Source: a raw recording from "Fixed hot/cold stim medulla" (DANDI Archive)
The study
Live larval zebrafish are imaged by two-photon microscopy while the water flowing past them is warmed and cooled, to ask how neurons of the medulla represent hot and cold. Optical planes through the hindbrain were recorded one after another, each during its own run of the same roughly 18 min temperature sequence.

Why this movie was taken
It is one plane (index 17) of fish 92, 5 days old, nac -/-; Elavl3-H2B:GCaMP6s, one of many recordings and not chosen for what it shows. The calcium indicator sits in neuronal nuclei, which brighten when the neuron is active. One grey panel, aimed at the medulla; neighbouring regions may be included. 171 frames, each a 6.3 s average of 15 raw frames, cover 0 to 1068 s; pixels 0.893 µm (field about 400 µm). Water starts at 24.5 °C; approximate course: cooling to 19.1 (25-79 s), warming in steps to 32.5 (by 220 s), cooling to 17.7 (309-413 s), warming to 24.4 (497-541 s) and 31.4 (627-662 s), cooling to 25.4 (730-807 s) and 18.0 (867-941 s), warming to 27.4 (977-1011 s), cooling to 24.6 (1025-1052 s), warming to 28.2 at the end. Lightly smoothed, fixed contrast, no motion or bleaching correction; fine speckle is photon noise, focus can drift, orientation may be rotated or mirrored.

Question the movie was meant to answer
Does nuclear calcium signal in this plane change with water temperature, and if so where and when?

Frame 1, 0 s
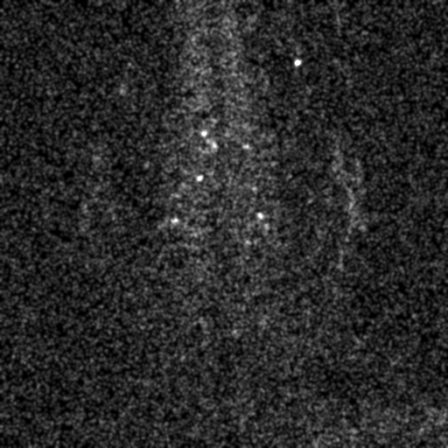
The medulla, the caudal hindbrain, receives temperature information from sensory neurons of the trigeminal and spinal systems and helps turn it into swimming commands. In other larval zebrafish work, hindbrain neurons include cells that follow heat level, cells that respond to its change, and cells tied to swimming. Here, histone-tethered GCaMP6s sits in neuronal nuclei: spikes open voltage-gated calcium channels, calcium reaches the nucleus, and the sensor brightens and then fades over seconds (decay times of 3.5-4.1 s are reported for this nuclear sensor, PMC8154985), so each nucleus reports a smoothed record of recent firing. Cooling and warming the water will test which cells track cold, heat or the change itself.

At 24.5 °C, before any stimulus, most of the population is quiet or too dim to resolve. Faintly labelled tissue forms a band along what is probably the midline, and only about ten compact spots of nuclear size stand out within and beside it, on both sides. These may be tonically firing neurons, but high sensor expression or unhealthy cells with calcium-loaded nuclei would look the same in one frame; only change over time can separate them. A thin, irregular strand runs farther lateral. It could be a tissue boundary, but in a more dorsal plane of this fish a similar lateral edge carries labelled nuclei, so it may be a thin row of neurons.

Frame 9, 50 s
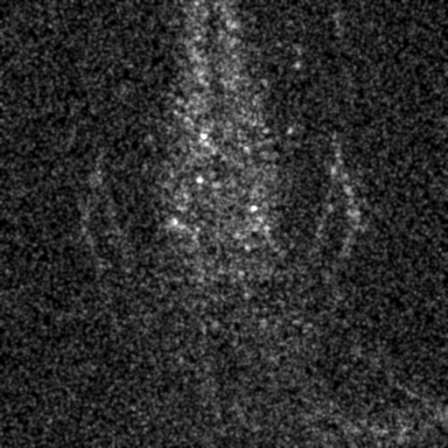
Cooling, which began at about 25 s, is probably starting to recruit medullary neurons. Through 31 s the nuclei on either side of the darker midline seam change little, but by 44-50 s both columns carry more GCaMP6s signal, with extra nucleus-sized spots on both sides, including one medial to a nucleus that had faded by 31 s. The water is then near 22 °C, after falling at a steady 0.1 °C per second. A delay of some 20 s would fit cold-sensitive afferents gradually driving a bilateral population, with slow nuclear calcium adding lag.

A shift in focus explains this less well: the columns and seam keep their outlines, and the tissue has slid only about 2 µm along the body axis. The lateral strand now has a mirror partner, so the two outline a paired structure, perhaps the lateral edge of the hindbrain or cells just beside it.

Several compact nuclei stay bright before and during cooling, which argues against cold driving them. The isolated lateral spot was largely gone by 6 s, before any stimulus, so its loss is not a temperature response.

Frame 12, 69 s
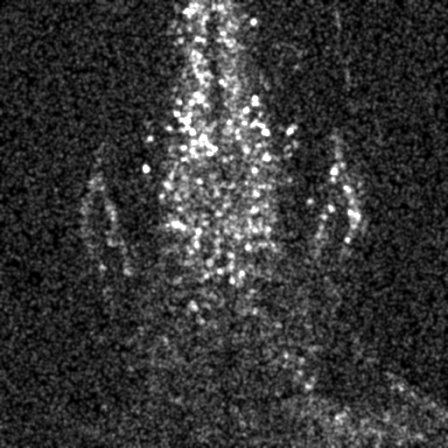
Dozens of medullary neurons fire nearly together late in the cooling. Recruitment starts small: by 57 s, near 21 °C, a few nuclei along the lateral edges have brightened, as has an isolated nucleus beside the hindbrain, and many of these hold through 63 s. By 69 s, near 20 °C, H2B-GCaMP6s lights up about three times as many nuclei in both columns, most densely in the narrower half, with the midline seam still dark.

The water cools at a steady rate, so a surge this abrupt suggests either a cold threshold amplified by recurrent circuits or a swim or struggle bout engaging motor and arousal networks; no behaviour is shown. A chance bout is less likely, because other planes of this fish, recorded in their own runs, brighten bilaterally at the same stage, although cold itself may provoke swimming. Those planes keep their focus, and here too the columns keep their outlines while nuclei hold their places and new ones appear among them, so depth change is not needed to explain the surge.

Bead-like, nucleus-sized spots also brighten along one lateral strand, so the strands probably include labelled neurons that share the response.

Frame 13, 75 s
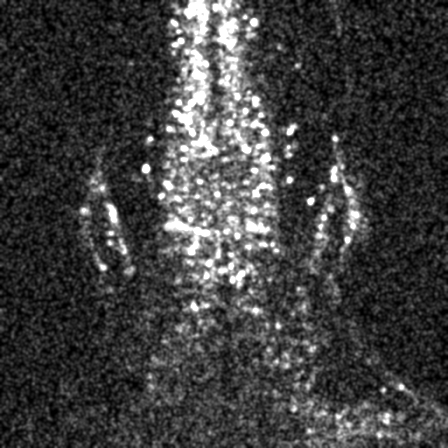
The population response grows and spreads as the water reaches its coldest point, about 19 °C. Most nuclei lit at 69 s hold their places and stay bright or brighten further, while the gaps between them fill in, so this looks like sustained or still-recruiting firing rather than a volley already fading. Both columns now take part, and the narrower half, toward the spinal cord, is densest. In the broader half, a transverse row of nuclei strengthens on one side and a cluster appears at the same level opposite, perhaps a segmentally arranged group.

Isolated cells lateral to the hindbrain brighten too, possibly ganglion neurons; one near the broader half is new. Continued cold drive fits. The aftermath of a struggle could add to it, since nuclear GCaMP6s decays over several seconds.

The beaded lateral strands and faint nuclei in tissue rostral to the broad end rise severalfold, in step with the medulla, while the unlabelled surroundings do not change. In a more dorsal plane of this fish the corresponding lateral edge and rostral tissue also light up at this stage with focus held, so the cold-related activity probably reaches well beyond the medulla. Rewarming should show whether the activity follows cold.

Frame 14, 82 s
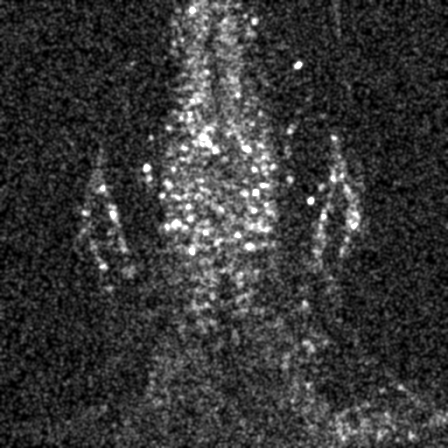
Much of the caudal population stops reporting strong activity just as cooling turns to warming. Nuclei in the narrower half, the brightest at 75 s, lose more than half of their added signal and leave a diffuse glow with a few spots. In the broader half, many nuclei hold their places, including a cluster beside the midline where the columns widen, an opposite partner, and parts of the transverse row, and only about a third of the added signal goes.

The water is back near 20 °C, about where it stood at 69 s, and the broader columns are about as bright as they were then, so those cells could simply be following how cold it is. The quicker caudal fall may reflect colder tuning, cells driven by falling temperature, or the end of a struggle-related burst.

The fall is no faster than nuclear GCaMP6s can decay, and tissue beyond the broad end and the lateral strands dim in step, so a change of depth is not needed. Not everything falls: an isolated cell lateral to the narrower half brightens clearly, and a small spot strengthens beside the bright lateral nucleus on the opposite side. They may be active ganglion neurons or cells shifted into focus.

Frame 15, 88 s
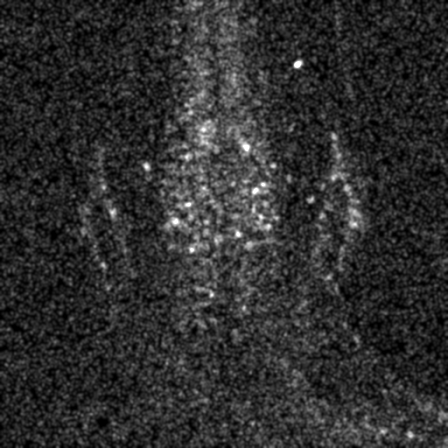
Activity now falls across the broader half too, leaving perhaps two dozen strong nuclei among a dim population. The contrast between a fading narrow half and a persistent broad half now looks more like a difference in timing than two lasting response types. The cluster beside the midline fades to a weak patch, while its opposite partner and scattered nuclei in both broad columns keep reporting high calcium.

The water has warmed to about 21 °C, and the columns carry about as much signal as they did near that temperature on the way down, at 57-63 s. That symmetry fits neurons switched on below a cold threshold, with the sensor lagging slightly. A pure response to falling temperature fits less well, because the water fell at a steady rate from 25 s while most neurons joined only after 63 s. Slow decay after a struggle is still possible.

The lateral strands dim with the rest but stay in place, and the tissue has only slid back about 2 µm along the body axis. The isolated cell beside the narrow half stays bright while other lateral cells weaken, so the loss is uneven.

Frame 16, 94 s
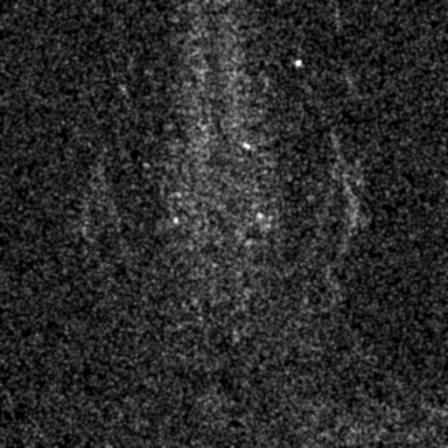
The medullary population is nearly quiet again, about 15 s into rewarming. Most of the nuclei resolved at 88 s merge into a diffuse glow within one frame. What remains is one nucleus near the midline, one in the opposite column, a small group across from it, and the isolated cell beside the narrow half. This sparse pattern resembles the one before cooling.

The water is near 22.5 °C, and the columns are about as dim as they were near that temperature at 44 s, before the surge. The signal above rest drops by about three quarters in 6 s, which is close to the decay expected of the nuclear sensor once firing stops. The seam, columns and lateral strands are still present, and the tissue has only slid back some 3 µm along the body axis since the coldest point, so the plane has probably changed depth little and the quiet is mostly a real fall in calcium. The strands and the tissue beyond the broad end dim along with the medulla, as cells sharing the response would.

Other planes of this fish go quiet at the same stage. The persistent nuclei could be tonically active or simply strongly labelled.

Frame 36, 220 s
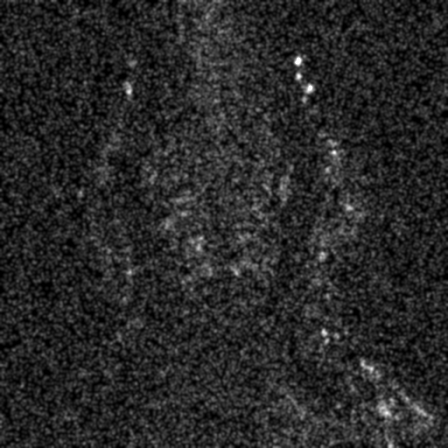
Over two minutes of warming toward 32.5 °C, the medulla in this plane shows no surge comparable to that of 69-75 s, but two smaller events occur. At 113-119 s, just after the first rewarming ends near 24 °C, neurons on both sides of the midline brighten, most clearly in the narrower half; this has faded by 126-138 s. Two other planes of this fish also brighten within this period in their own runs, one strongly, so a response to the rewarming is plausible, though swimming could do the same. At 214 s, as the water passes about 31 °C, paired patches of nuclei brighten in the broader half. A more dorsal plane with steady focus gains many bright nuclei at the same moment, so heat-driven firing probably contributes.

Depth change now matters as well. The columns dim by 157-176 s as the water nears 29 °C, partly recover during the slight cooling to 27.9 °C, and at 220 s the seam and columns nearly vanish while spots light up in a lateral chain and beyond the broad end. Firing would not erase the midline anatomy, so heat may be shifting tissue or mount.

The isolated lateral cell is bright through much of 157-220 s, when the plane has moved, but it was also bright at 94 s in little-changed tissue, so activity and depth both remain possible.

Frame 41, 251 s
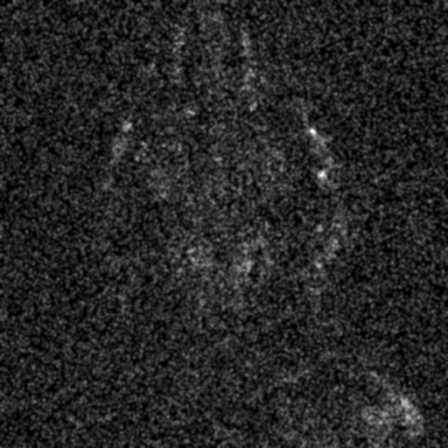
The medulla shows no sustained population activity while the water stays near peak heat, but it can hardly be judged here, because the plane seems to keep moving through the tissue. Along both lateral chains, the bright cells hold their places for a frame or two and then vanish, while others nearer the broad end appear. By 251 s the brightest spots have moved well along the chain. Such a bilateral handover fits a plane sweeping along a sloping surface better than a spreading wave of firing, so the hot-driven ganglion neurons I suggested at 220 s now look less likely.

Inside the broad half, paired groups of nuclei on opposite sides emerge at 232 s, are sharpest at 239 s and are almost gone by 251 s. They could be heat-responsive neurons firing briefly, but passage through focus would look the same. Two thin strands newly flanking the midline in the narrow half are probably tissue edges, again suggesting a change of depth. Any medullary heat cells may simply be out of view.

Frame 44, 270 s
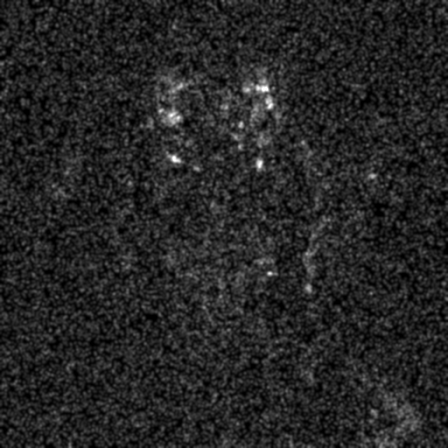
Paired groups of medullary neurons now carry strong nuclear calcium on both sides of the midline, in the narrower half near where the columns widen, while the water stays near peak heat. They emerge in steps: diffuse patches and a few spots at 258 s, compact nuclei by 264 s, and tight bilateral clusters by 270 s. One nucleus on each side keeps its place from 264 to 270 s, and at least one of them brightens, as a heat-driven or swim-related cell might.

Most of the build-up, however, is turnover: a bright nucleus at 264 s is gone 6 s later and others appear nearby. The thin strands beside the narrow half vanish by 258 s and the lateral chains lose their bright cells, so the plane is probably still moving and has reached a different cell group. These could be reticular or inferior olive neurons, but depth is unknown. With temperature steady, heat alone does not explain this late onset.

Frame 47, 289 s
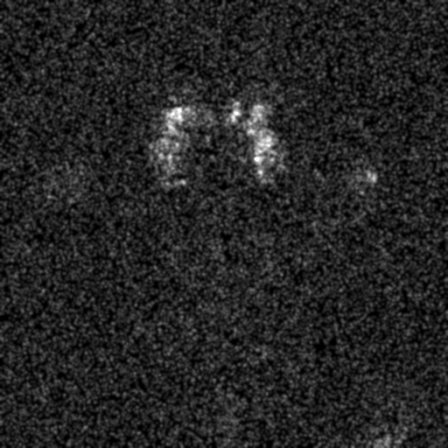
The medulla shows two packed groups of labelled nuclei in place of the sparse bright cells of 270 s, but the water is still steadily hot, so this probably isn't a new thermal response. At 276 s the nuclei are still compact, and one beside the midline keeps its place and brightness, though its opposite partner has already faded. By 283 s the spots give way to broader, textured patches, and by 289 s these form two near-continuous, mirror-image columns around a dark core, perhaps neuropil or a ventricle.

Both columns also extend toward the broad half while their opposite ends retreat. Neurons cannot migrate about 20 µm in 19 s, so the plane is probably still sweeping through a sloping cell group, revealing many nuclei at resting brightness; a spreading wave of firing is less likely. The lateral strand fades too, and tissue beside the columns changes. The nucleus that held its place dims by 283 s, which falling calcium or lost focus could explain.

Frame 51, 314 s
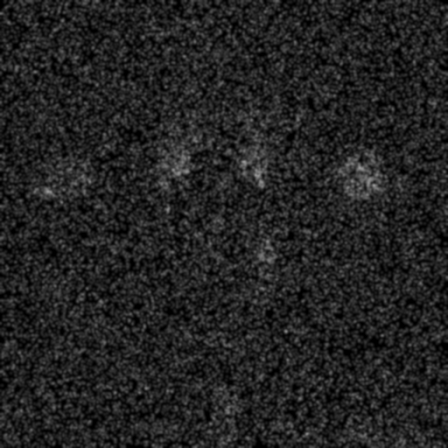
The two columns of medullary neurons fade out while a paired cell group farther lateral comes into view, and both changes begin before the water starts cooling at 309 s, so the cold ramp cannot have caused them. At 295 s the columns are still dense with nuclei. By 302 s they lose signal first at the end where they nearly meet across the midline. The opposite tips last longest and leave only faint patches by 314 s.

Meanwhile, one lateral group grows from a single compact spot into a rounded, grainy cluster about 40 µm across. Its fainter partner lies about as far from the midline on the other side. Their shape and symmetry suggest cranial sensory ganglia, but their identity is unproven.

Ganglion neurons answering sustained heat while medullary firing falls is possible. The ordered retreat of whole columns better fits a plane still drifting through the tissue, perhaps ventrally, so this interval says little about temperature coding.

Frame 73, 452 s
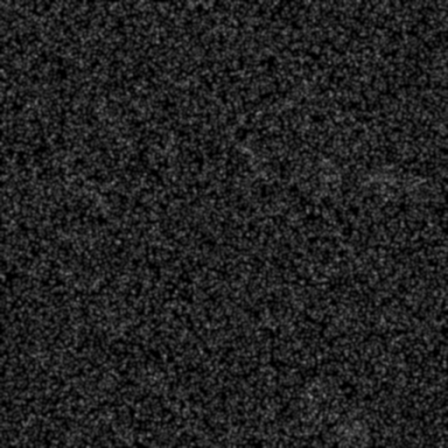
The second cooling, to a colder minimum than the first, brings no broad medullary surge into view, but this is not a fair test of cold tuning because the medullary columns are already lost by 339 s. Other planes of this fish that kept their tissue in focus show a strong bilateral surge at this stage, largest near 400-420 s, so the missing response here probably means missing neurons. A small patch near the midline lasts until 358 s, then goes too. The plane probably lies at the ventral margin of the brain or below it.

The paired lateral groups fade unevenly: one partner is only a faint trace after 408 s, while the other changes from a rounded cluster to a wedge with a bright medial edge, then nearly disappears by 452 s. Ganglion neurons could be losing activity, but the changing outline favours drift or tilt.

The best candidates for cold-driven cells are a few compact spots near the midline at the caudal end. Two stay within about a micrometre of the same place from 383 to 408 s, brighten as the water cools through about 22-20 °C and fade by 421 s, after cooling stops. A third, more rostral, lasts from about 402 to 421 s. The caudal-to-rostral order, followed by faint paired patches still farther rostral at 427 s, also fits cells passing through a moving plane.

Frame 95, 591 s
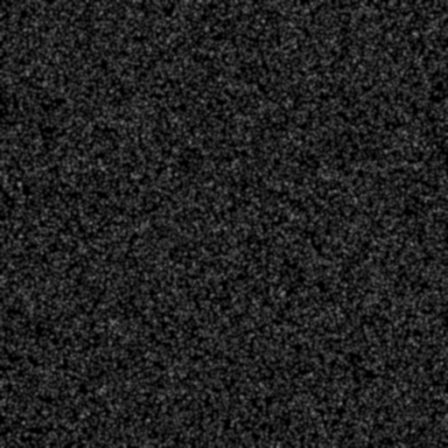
The medulla can no longer be read in this plane: no nucleus rises above photon noise from 477 s onward, and only an extremely faint remnant of one lateral group lingers, until about 515 s. The water stays near 17.7 °C until 497 s and then warms by almost 7 °C, yet no cell brightens and holds its place. This says nothing about whether medullary neurons answered the warming, because even silent nuclei should give some resting H2B-GCaMP6s signal, and earlier whole columns of them were visible.

The focal plane has probably passed out of the labelled brain, continuing the drift. Bleaching would not explain the ordered sweep through different cell groups, though a loss of excitation or collected light could contribute now.

By 541 s the water is back near its starting temperature, but the original anatomy does not return. Temperature-driven movement that reverses with the water therefore cannot explain the loss by itself; lasting displacement of the fish or mount fits better.

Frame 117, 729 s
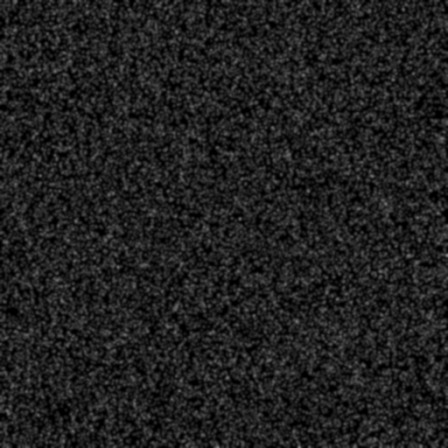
The medulla stays out of view, so the second warming, from 24.4 to 31.4 °C at 627-662 s, goes untested here. In the sampled frames before, during and after the ramp, and through more than a minute of steady heat, no nucleus rises above photon noise and keeps its place. The slightly brighter patches never recur at the same site, whereas a neuron firing under sustained heat should hold H2B-GCaMP6s signal in one fixed nucleus.

The heat does add one piece of evidence about the drift. Near 31 °C and above during the first warming, labelled cells were still in view; now, at a similar temperature, none are. Temperature alone therefore does not set which tissue lies in focus, which further supports lasting displacement of the fish or mount, although lost excitation or light collection remains possible. The absence of signal is not evidence that medullary neurons ignore heat.

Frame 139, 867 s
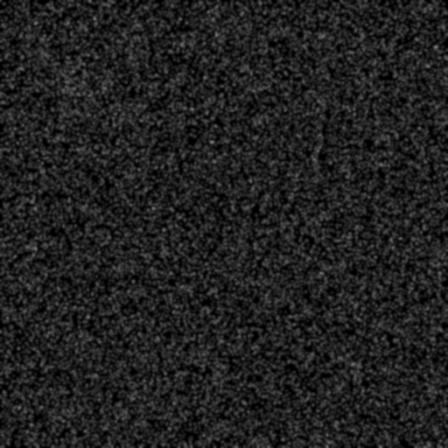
Medullary neurons remain out of view, so the cooling from 31.4 to 25.4 °C (730-807 s) gives no usable test of cold responses. No nucleus rises above photon noise and holds its place during the ramp or the following minute near 25 °C.

Some tissue may be edging back toward focus, however. A diffuse, grainy glow, tens of micrometres across, emerges at about the same site from roughly 770-790 s, partway through the cooling, and strengthens steadily through 823, 842 and 867 s, unlike the earlier patches that never recurred. By 867 s a thin, curved line also appears on the other side of the field. Its shape suggests a tissue or skin edge rather than a row of nuclei, but one frame cannot establish that.

The glow begins while the water is cooling, so cold-active cells are possible. But it keeps growing after the ramp, when temperature barely changes, and resolves into no nuclei, so tissue slowly returning toward the plane is likelier. If the line persists, the drift may be partly reversing.

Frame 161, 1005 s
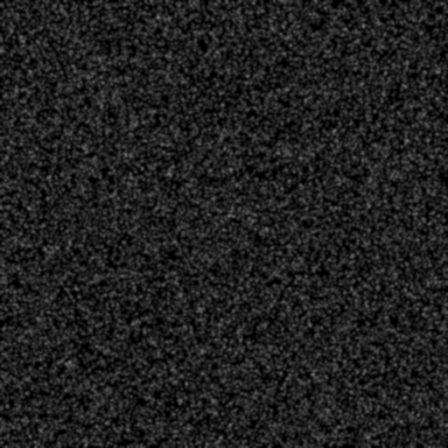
Medullary neurons stay out of view through the last cooling, from 24.2 to 18.0 °C, and most of the rewarming, so neither ramp is tested here: no nucleus rises above photon noise and keeps its place. Other planes of this fish with tissue still in view brighten during this cooling, as they did in the first two.

Only the diffuse, grainy patch is trackable. It is strongest from about 885 to 970 s, during cooling and in the coldest water, and loses about half of its signal between 980 and 1000 s as the water warms, but does not disappear. Cold-active ganglion neurons could produce that timing, but the patch was already present near 25 °C, resolves into no nuclei, and moves by roughly 15 µm. Out-of-focus or autofluorescent tissue moving through the plane, perhaps as cooling and warming displace the mount, is likelier; one cycle cannot separate these.

The curved line at 867 s does not persist, apart from a doubtful trace nearby at 936 s, so a return toward focus is not supported; the original anatomy is still missing.

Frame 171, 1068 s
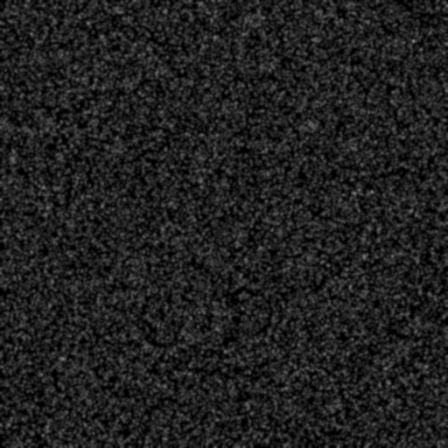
Medullary neurons remain out of view to the end, so the last mild cycle, cooling to 24.6 °C and rewarming toward 28.2 °C, tests nothing: no nucleus rises above photon noise and keeps its place.

The diffuse patch persists weakly until about 1040 s and then sinks toward the noise. It does not strengthen as the water cools to 24.6 °C, although it was clearly stronger near that temperature around 850 s. This weakens a fixed link between temperature and the patch, whether through cold-active ganglion neurons or thermal displacement.

For the medulla, only the first cooling and part of the first warming were observed with recognisable anatomy. The bilateral surge at 69-75 s is probably a real rise in firing, because the tissue kept its outlines and other planes of this fish brighten at the same stage. This plane never tested it again, but those planes repeat it in the two later deep coolings, which makes a chance struggle an unlikely cause. Whether neurons sense the cold directly or fire with cold-evoked swimming, and which cells prefer heat, cannot be settled from this plane.

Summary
The medulla receives temperature signals from trigeminal and spinal sensory neurons and helps shape swimming. H2B-GCaMP6s reports firing as a slow rise in nuclear calcium. At 24.5 °C only a few nuclei stood out. Brightening began at about 44-50 s, during the first cooling, near 22 °C. At 69-75 s, as the water reached about 20-19 °C, dozens of nuclei on both sides of the midline brightened nearly together, with cells lateral and rostral to the medulla. They faded from 82 to 94 s as the water warmed back through about 20-22.5 °C. Smaller bilateral rises followed at 113-119 s, after that rewarming, and at 214 s, near 31 °C.

From about 220 s the plane probably swept ventrally through different depths, showing paired clusters (270 s), continuous columns (289 s) and paired lateral groups (314 s). The medullary columns were lost by 339 s, and no nucleus could be followed from 477 s to the end. Lasting displacement of the fish or mount is the likeliest cause.

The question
Yes for the first cooling; this plane cannot answer for most of the rest. Nuclear signal rises across both medullary columns as the water falls below about 21 °C and is nearly gone by 22.5 °C on rewarming. Signal is similar at similar temperatures on the way down and up, so the timing fits a cold threshold with sensor lag. A response to falling temperature alone fits less well, because cooling was steady long before the surge. Focus shift is unlikely: the tissue kept its outlines and slid only about 3 µm.

Comparison recordings support this. Three other planes of this fish and two other fish brighten in the first cooling and in both later deep coolings. In one neighbouring plane most first-cooling nuclei respond again, and the response shrinks during the steady 18 °C hold, so it adapts. The 214 s rise coincides with a heat-period rise in that plane but also with drift here, so it is weaker evidence. Changes at 220-314 s follow depth better than temperature. From 339 s the later ramps are untested here, and the blank frames at 591 and 1068 s are not evidence of silence. No individual cell can be assigned hot or cold tuning, and swimming was not recorded.

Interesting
1. The surge was abrupt although cooling was gradual. This could mean a cold threshold amplified by recurrent circuits, or cold-evoked swimming. I am fairly sure that firing rose, and unsure of the cause. A neighbouring plane also shows one large surge at a steady 24.6 °C, about 550 s into its run, with a rather different pattern of cells, so non-thermal bursts do occur. Tail tracking during repeated coolings of different speed would separate these.

2. The caudal half lost its signal faster than the rostral half at 82 s. It could hold cells with colder tuning or cells sensitive to falling temperature. The difference is clear, but it was seen once. Holding the water at several cold steps in a stable plane would tell these apart.

3. Paired bead-lined loops flank the hindbrain at 82 s and share the cold response, and rounded paired groups appear by 314 s. The loops are probably rows of neurons at the lateral edge of the hindbrain, since a more dorsal plane has labelled nuclei there; the rounded groups might be cranial ganglia. The pairing is clear; the identities are guesses. Anatomical stacks registered to an atlas, with ganglion markers, would identify them.

